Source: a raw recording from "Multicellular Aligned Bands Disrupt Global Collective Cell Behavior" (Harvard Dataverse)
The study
The authors confine primary pig aortic valve interstitial cells to circular collagen islands, nominally 400 µm across, microcontact-printed on soft (~20 kPa) polyacrylamide gels, and study how the cells organise and behave as a group. Islands are left untreated or depleted of calcium with 1 mM EDTA from 24 or 48 h after seeding.

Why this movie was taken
It is one of several islands imaged daily to test calcium depletion; this one belongs to the 48 h group. Frames 1 and 2 (culture days 1 and 2) are inferred to precede EDTA, which stays on through frames 3 and 4 (days 3 and 4). The four frames are at 0.0, 23.9, 47.1 and 70.8 h; day 1 is about 24 h after seeding. Grey is 20x phase contrast, with no fluorescent marker; 0.70 µm per pixel, field 694 µm. Cell type is inferred from the paper, and group is read from the authors' slides. Frames were binned, background-evened and not registered; position, focus and contrast vary between visits, and single cells cannot be followed between frames.

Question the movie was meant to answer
How do the number, shape and arrangement of cells on the island compare before and after calcium depletion?

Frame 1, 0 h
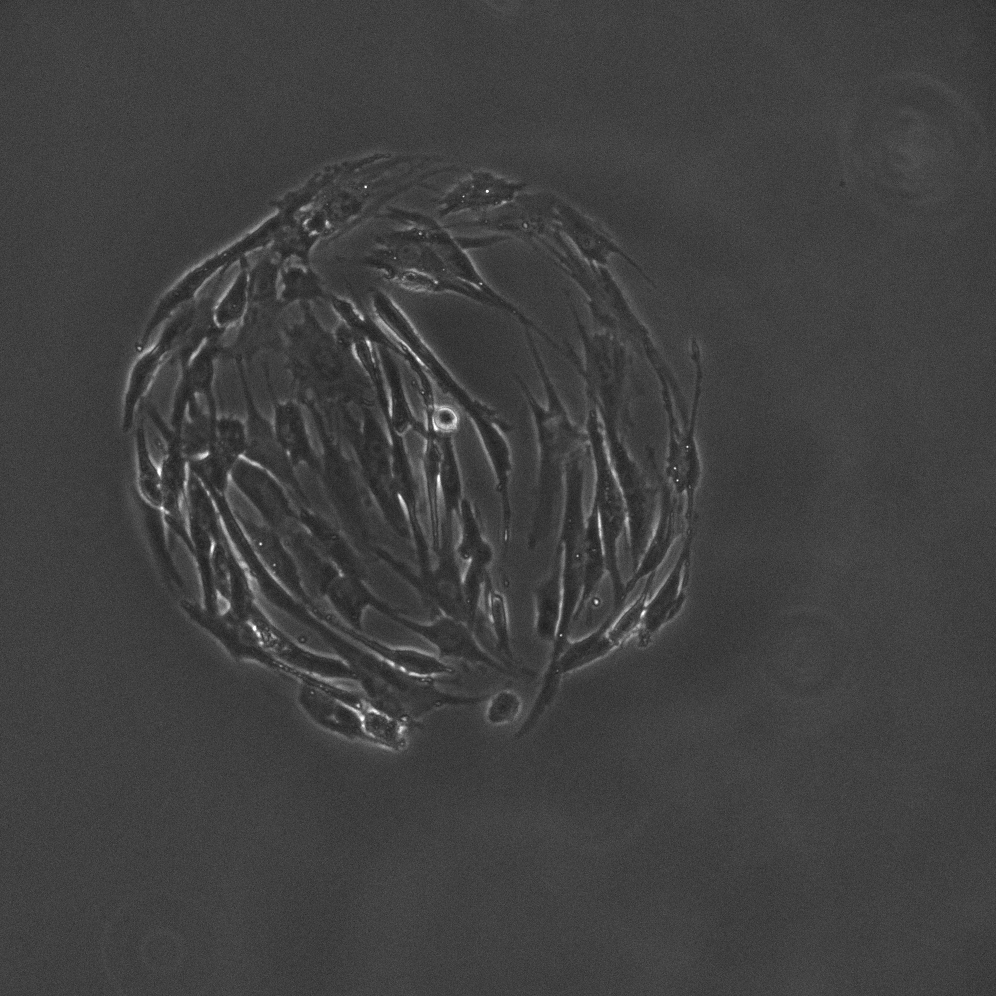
Valve interstitial cells, the fibroblast-like cells that maintain the leaflet's matrix, are here confined to one collagen island. They presumably grip the collagen through integrins and pull on the soft gel with actomyosin. Bare polyacrylamide offers almost no adhesion, so the patch border becomes the colony's edge. Neighbours can also link through cadherins, whose adhesive domains need extracellular calcium. EDTA will therefore test how far the group's organisation depends on calcium-dependent contacts, although it also binds magnesium, more weakly, and integrins use magnesium, so cell-matrix grip could weaken too.

About a day after seeding, and presumably still untreated, the cells have attached, spread and elongated, filling a disc about 420 µm across. Most are spindles with long tapering processes. Those at the rim curve along the border, as elongated cells often do at an adhesive edge, while interior cells already form streams that fan from a knot of cells near the upper-left rim and gather again near the lower rim. Broad, flat cells lie just inside that upper-left knot. The layer is not yet confluent: open collagen separates the streams, most widely in the upper right interior, and many cells touch only along their flanks or at their tips. One small, round, phase-bright cell in the interior and a duller rounded one at the lower rim could be dividing, dying or poorly attached; a single frame cannot say which.

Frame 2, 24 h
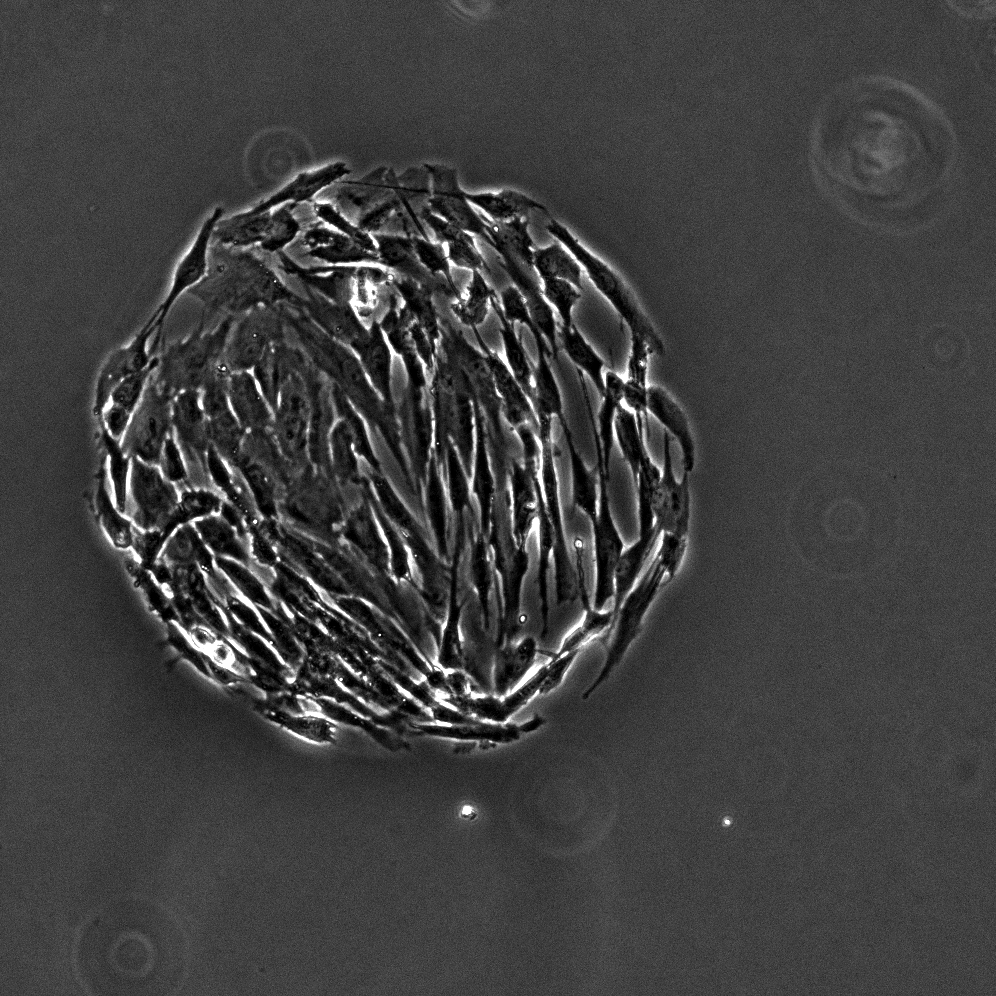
The colony has become much more crowded while keeping to its collagen footprint, probably mainly because the interstitial cells have proliferated, with some spreading. The wide opening in the upper right interior is now occupied by cells, and more cell bodies, shorter on average, lie side by side. The surrounding gel remains uncolonised, so adhesion still sets the border. Two adjacent round, phase-bright cells at the lower-left rim could be fresh daughters, but also dying or loosely attached cells.

The new cells have joined the existing streams rather than making the colony more ordered: one stream descends through the centre and right, another slants across the lower left, and they still converge near the lower rim on the axis they held a day earlier. Local alignment is about the same overall, and somewhat lower near the top, where short cells now lie at mixed angles. Elongated cells that crowd together commonly align through contact and steric constraint, so newcomers probably take their direction from neighbours where a stream already exists. The upper-left interior holds broad, flat cells that obscure the earlier fan there, and collagen slits persist on the right. Sharper phase contrast exaggerates the cell outlines, but not the filled gap. This is presumably the last calcium-replete baseline: dense and largely aligned, but not yet confluent.

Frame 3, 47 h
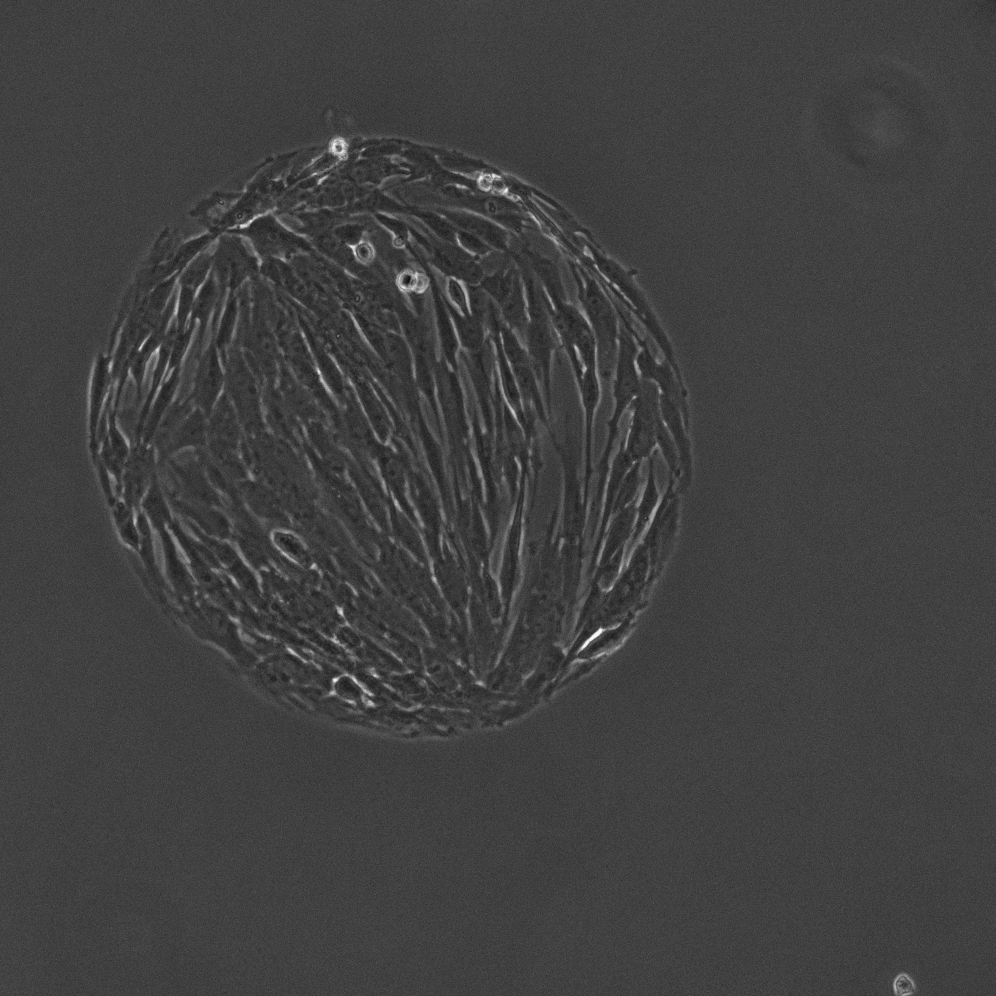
After roughly a day in EDTA, by the inferred schedule, the interstitial cells have not rounded up en masse, separated or peeled off; the colony is fuller and modestly more ordered. Cells cover most of the collagen disc with a smoother rim, probably through further proliferation and spreading, though several long slits, the largest about 75 µm, still part the streams on the right. Lower contrast softens outlines, so cell number is uncertain.

The formerly broad-celled upper-left interior now shows elongated outlines, and the streams again fan clearly between convergence points near the upper-left and lower rims, the layout the colony had when it was sparse. Confined, crowded spindles often form such a pattern, balancing mutual alignment against the curved border. Integrin grip and steric packing may suffice to sustain it: in confined rat embryonic fibroblasts, the calcium chelator EGTA reduced cadherin-based adhesion without changing single-cell traction [PMC8478414]. Alternatively, 1 mM EDTA may leave enough free calcium for cadherins, since standard media contain about 1.8 mM. Without an untreated island here, EDTA's contribution cannot be separated from maturation.

Several round, phase-bright cells, some paired, sit in the upper region, either dividing or detaching.

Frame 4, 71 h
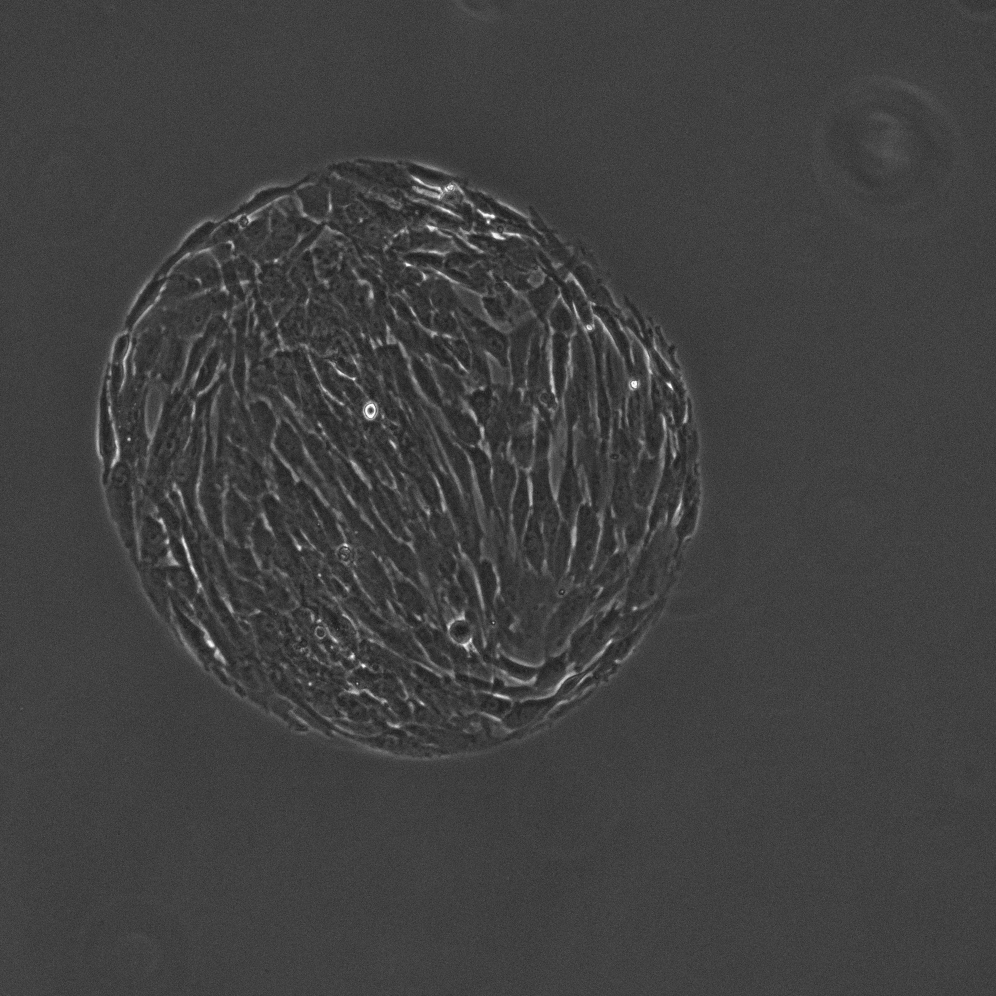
After about two days in EDTA, by the inferred schedule, the interstitial cells still hold the collagen disc, about 430 µm across, as one nearly confluent sheet, so cell-matrix grip has not failed. Packing has in fact gone further: the long slits that parted the streams on the right have mostly closed, and shorter cells lie end to end where long spindles ran. A few small openings remain, including an angular one in the upper right interior, but open collagen has shrunk overall, so they do not suggest that the sheet is coming apart.

What declines is order. The main stream still slants through the centre toward the lower rim, but near the top and upper left, where cells fanned from a convergence point, many are now shorter, broader and polygonal, with mixed orientations. The lower convergence has also loosened: a smooth patch, either exposed collagen or a very flat cell, is bordered by cells curving along the rim. Crowding may have shortened the cells and scrambled them; weakened cadherin links could also contribute, as could ordinary remodelling. Confined rat embryonic fibroblasts became more compact between 24 and 48 h in culture without a chelator [PMC8478414]. Without an untreated control, the movie cannot decide.

The earlier round pairs are gone, having either respread or detached, and few bright round cells remain, arguing against mass rounding. Outlines are too crowded for a reliable count.

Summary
Aortic valve interstitial cells grip a collagen island, presumably through integrins, while the bare gel around it gives little hold. Proliferating, elongated cells are thus forced to pack within a disc about 420 to 440 µm across.

At 0 h the spindles already ran in streams between convergence points near the upper-left and lower rims, with rim cells following the border and open collagen between them. By 24 h, crowding had filled the widest gap, probably through division and spreading, but local alignment had not increased. By inferred schedule, EDTA was present in the next two frames. At 47 h the cells covered most of the disc and the fan between the two points was clear again; long slits remained on the right, and several round cells lay in the upper region. At 71 h the sheet remained attached and was fuller still, with most slits closed, and its central stream persisted, but cells were shorter, those near the top were less aligned, and the lower convergence had loosened.

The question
Partly. Before depletion (0 and 24 h), cells filled the open collagen, so their number very probably rose, while alignment stayed about the same. After depletion (47 and 71 h), the colony stayed attached and gaps kept shrinking, so cell number probably held or rose, but outlines are too dense to count. Most cells stayed elongated, though shorter by 71 h. Alignment was highest at 47 h, by a small margin, then declined at 71 h, mostly near the top, where broader, polygonal cells appeared. The movie therefore shows no collapse or thinning, and a late, regional loss of order.

It cannot assign either change to EDTA: no untreated island was available, timing is inferred, and free calcium and cadherins were not measured. A neighbouring island of the same group (EDTA48h_B1_ROI1) followed the same course, becoming fuller but less ordered on the last day. In contrast, two islands given EDTA from 24 h thinned visibly by the last day, with open collagen between separate, elongated cells. That suggests that prolonged or earlier depletion can cost cells, but those islands were smaller and had a day more of EDTA.

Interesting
First, the interior stream keeps its axis to within about 5° from 0 to 71 h despite crowding and presumed EDTA. Early alignment may template later cells, or the substrate may bias direction. Persistence is clear, its cause uncertain; compare axes across many islands and track cells by time-lapse.

Second, the convergence points near opposite rims are present from 0 h, the upper-left one obscured at 24 h, and both are disturbed by 71 h. These could be orientational defects where contractile stress concentrates, making order vulnerable there. I am moderately confident of the pattern but not of the stress; map orientation and traction in treated and untreated islands, with and without myosin inhibition.

Third, order falls while the sheet becomes fuller, here and in the neighbouring island. Crowding alone might shorten the cells and erode alignment, since the thinned 24 h-EDTA islands keep long, aligned spindles. This is a correlation in a few islands; vary seeding density with and without EDTA. Round cells in the upper region at 47 h might mark local division or loss near where order fails, but they are few. Time-lapse with a nuclear label, plus mitosis and caspase markers, would separate division, death and detachment.

